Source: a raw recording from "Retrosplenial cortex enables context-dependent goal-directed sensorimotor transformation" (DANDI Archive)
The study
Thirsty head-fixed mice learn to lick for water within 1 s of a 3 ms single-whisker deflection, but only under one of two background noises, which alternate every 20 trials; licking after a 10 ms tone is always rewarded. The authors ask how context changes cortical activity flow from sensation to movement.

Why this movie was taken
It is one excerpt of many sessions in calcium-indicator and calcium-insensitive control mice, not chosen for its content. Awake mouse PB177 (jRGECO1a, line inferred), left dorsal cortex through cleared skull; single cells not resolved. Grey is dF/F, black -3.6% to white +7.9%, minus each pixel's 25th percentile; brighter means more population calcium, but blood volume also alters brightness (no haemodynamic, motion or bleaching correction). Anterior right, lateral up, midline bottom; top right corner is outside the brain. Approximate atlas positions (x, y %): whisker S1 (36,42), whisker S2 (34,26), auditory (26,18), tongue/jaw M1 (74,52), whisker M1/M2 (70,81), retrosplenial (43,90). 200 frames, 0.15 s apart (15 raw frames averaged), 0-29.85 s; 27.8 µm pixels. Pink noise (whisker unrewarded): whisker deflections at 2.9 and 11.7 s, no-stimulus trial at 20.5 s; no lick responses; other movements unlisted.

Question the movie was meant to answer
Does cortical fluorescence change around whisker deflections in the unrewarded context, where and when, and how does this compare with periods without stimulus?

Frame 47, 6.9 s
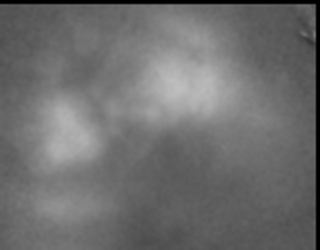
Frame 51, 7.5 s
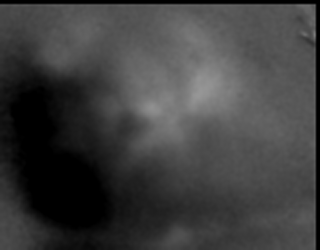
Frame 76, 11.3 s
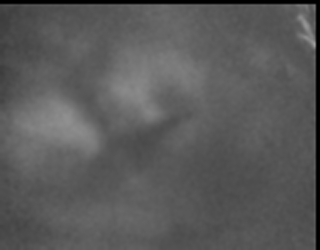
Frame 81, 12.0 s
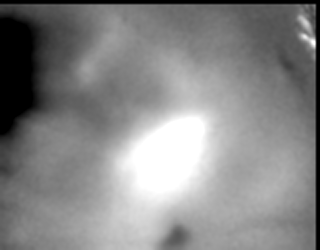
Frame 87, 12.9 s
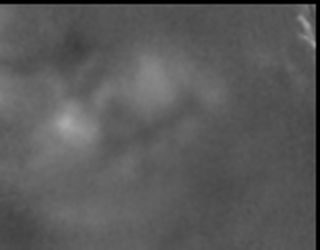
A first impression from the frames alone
Each paired orofacial low follows a face or whisker burst within about 0.3-0.6 s, yet spreads to frontal cortex that did not burst comparably. From notes and frames: bursts at 4.35-4.5, 13.5, 18.0 and 26.6 s precede lows at about 4.95, 14.1, 18.5 and 26.9 s. A smaller low at 20.4 s follows the 20.0 s burst. Frontal cortex becomes as low as face cortex although its preceding rise is weak, and the 18.5 s low lies beside the burst rather than on it. Local fatigue alone is therefore insufficient. Inference: long-range feedforward inhibition, loss of shared thalamic drive, or the end of a facial movement could link burst to network off-state. Frontal cortex also falls and recovers first at 26.7-27.3 s. Bursts are frequent, so chance pairing needs testing.

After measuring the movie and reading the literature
Face-cortex bursts precede some shared face-frontal dips
In one 30-second recording from an awake mouse, six of nine sharp dips in calcium signal shared by mouth and frontal cortex came about half a second after a flash in nearby face cortex, but only one of the four dips not used to notice the pattern did so, and no other recording clearly repeated it.

Mouse PB177 shows brief, deep falls in jRGECO1a fluorescence covering face S1, tongue/jaw S1, tongue/jaw M1 and, in most events, ALM. Spikes and facial video were not available, so low spiking, cause and mechanism are untested. The falls are mostly regional, their maps are similar, texture is stable, and the tdTomato movie shows only a slower frontal fall during licking. A calcium origin is likely but not shown.

The first reader's pairing holds in part. Six of nine lows had a face burst 0.3-0.6 s earlier, above circular shifts and linear surrogates at the standard threshold and in 23 of 27 ROI placements. But the pattern was noticed in this clip: with the five listed lows set aside, 1 of 4 is paired, which is chance. Window correction fails at the loosest threshold (p 0.093), and 8 of 14 bursts, including strong ones at 2.85, 8.55 and 24.0 s, have no such low.

The spatial claim is sound for the four main events: tongue/jaw M1 changed by -1.3 to +1.9 points while face cortex rose 3-7, yet M1 then fell 2-4, and at most a third of each low lay inside the burst. Local fatigue alone is insufficient.

The causal reading is weak. Frontal cortex was below its median just before or at the burst peak in 5 of 6 paired bursts, against 4 of 8 unpaired. It falls and recovers first at 26.7-27.3 s, but ALM is last at 14.1 s and clipping hides 4.95 s. I favour successive phases of a regional slow fluctuation, at only 45%: the negative lobe of the lag curve fails correction (p 0.07; 0.54 unfiltered), and the frontal-lead asymmetry (p 0.012) repeats in none of four other calcium movies. Facial movement and selected coincidence remain open.

The pairing did not clearly repeat in five movies; PB173 gives a hint at the strictest threshold, and most movies hold few lows. The low's map recurs in PB173.

The source paper reports zero-lag pre-stimulus correlations, including ALM with tjM1, and nothing I read on spontaneous lows or lags. The nearest result is the same laboratory's whisker-evoked, spike-confirmed suppression of tongue/jaw cortex (PMC8285666); spontaneous timing and the inclusion of ALM are what would be new. Awake local delta waves (PMC10015011) and shared quiet-wake deactivation (PMC6331430) make it largely expected. Averaging to 0.15 s, clipping and a 30 s excerpt limit timing claims. Whole-session burst-triggered averages with jaw and whisker video would decide.

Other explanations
1. Movement-linked change (unlogged jaw, whisker or grooming movement starting or ending): 22%. For: the same lab reported spike-confirmed transient suppression of tongue/jaw cortex after whisker stimulation (PMC8285666). Against: the lows are not locked to the deflections at 2.9 and 11.7 s. Not testable without movement traces.
2. Selected coincidence of frequent bursts and lows, with no real pairing: 15%. For: held-out lows 1 of 4 against 0.21 expected; no clear repeat in 5 movies; window chosen on this clip. Against: shift and surrogate tests, 23 of 27 ROI variants.
3. Burst-driven long-range inhibition or loss of thalamic drive: 10%. For: pairing above surrogates; low covers areas that hardly burst. Against: frontal cortex often already low before or at the burst; 8 of 14 bursts have no low; order differs between events.
4. Haemodynamic, movement or light artefact: 6%. For: no correction; tdTomato frontal cortex falls to about -3.5% during licking, with one-frame falls up to 1.85 points, and its map reaches r 0.53 with the low. Against: that fall lasts over a second; the lows here fall up to 3.3 (tjM1) and 5.6 (face) points per frame, are mostly brief, with stable texture.
5. Local fatigue alone: 2%. At 4.95 and 14.1 s tjM1 was at or below median during the burst yet fell about 4 points.

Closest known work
PMC8285666 (Esmaeili 2021; passages opened) is nearest: same lab. Whisker stimulation excites wS1/wS2, then activity transiently falls in tjS1 and tjM1; calcium and firing both fall, with tdTomato controls. Same: sensory excitation then brief orofacial low. Left as new: here the lows are spontaneous, not stimulus-locked, and ALM joins the low (it is excited there); that rests on one clip.
PMC10015011 (passages opened): awake mouse voltage imaging, about 2 Hz peak, about two thirds of power at 1-4 Hz, local source/sink/saddle waves. Differs: no orofacial burst-to-low pairing in the passages read.
PMC6331430 (review; passages opened): slow fluctuations in quiet wakefulness; local deactivation correlated between somatosensory and motor areas. Differs: no event timing of this kind in the passages read.
PMC9876570 (search abstract only): widefield deactivation dominant after awake ripples, especially retrosplenial.
PMC4686423 (search abstract only): thalamic reticular activation induces local slow waves, a possible mechanism.
PMC13313688 (source; parts opened): zero-lag correlations only.

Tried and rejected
Motion and lamp flicker as sole cause: no sign in corner trace or texture energy; whole-frame dimming does not explain the 18.45 s low. Slow blood-volume change: unlikely given speed against tdTomato. The detector found all visible lows (4.95, 14.1, 18.45, 27.0 s). Fixed face-to-frontal order: rejected. My first reading that the lag curve shows a face-to-frontal negative phase: not upheld after correction over lags. Replication: not found.
PROCESSING. Averaging 15 frames to 0.15 s cannot resolve shorter orders and can fold rhythms above 3.3 Hz to slower ones; a fast facial rhythm could be partly aliased. The 25th-percentile subtraction is a constant per pixel and cannot create timing. Black/white clipping blunts depths and hides order. A 30 s excerpt of about an hour, in which the pairing was also noticed, could produce an apparent pairing by selection.
Ten searches gave no exact match; that is weak evidence of absence.

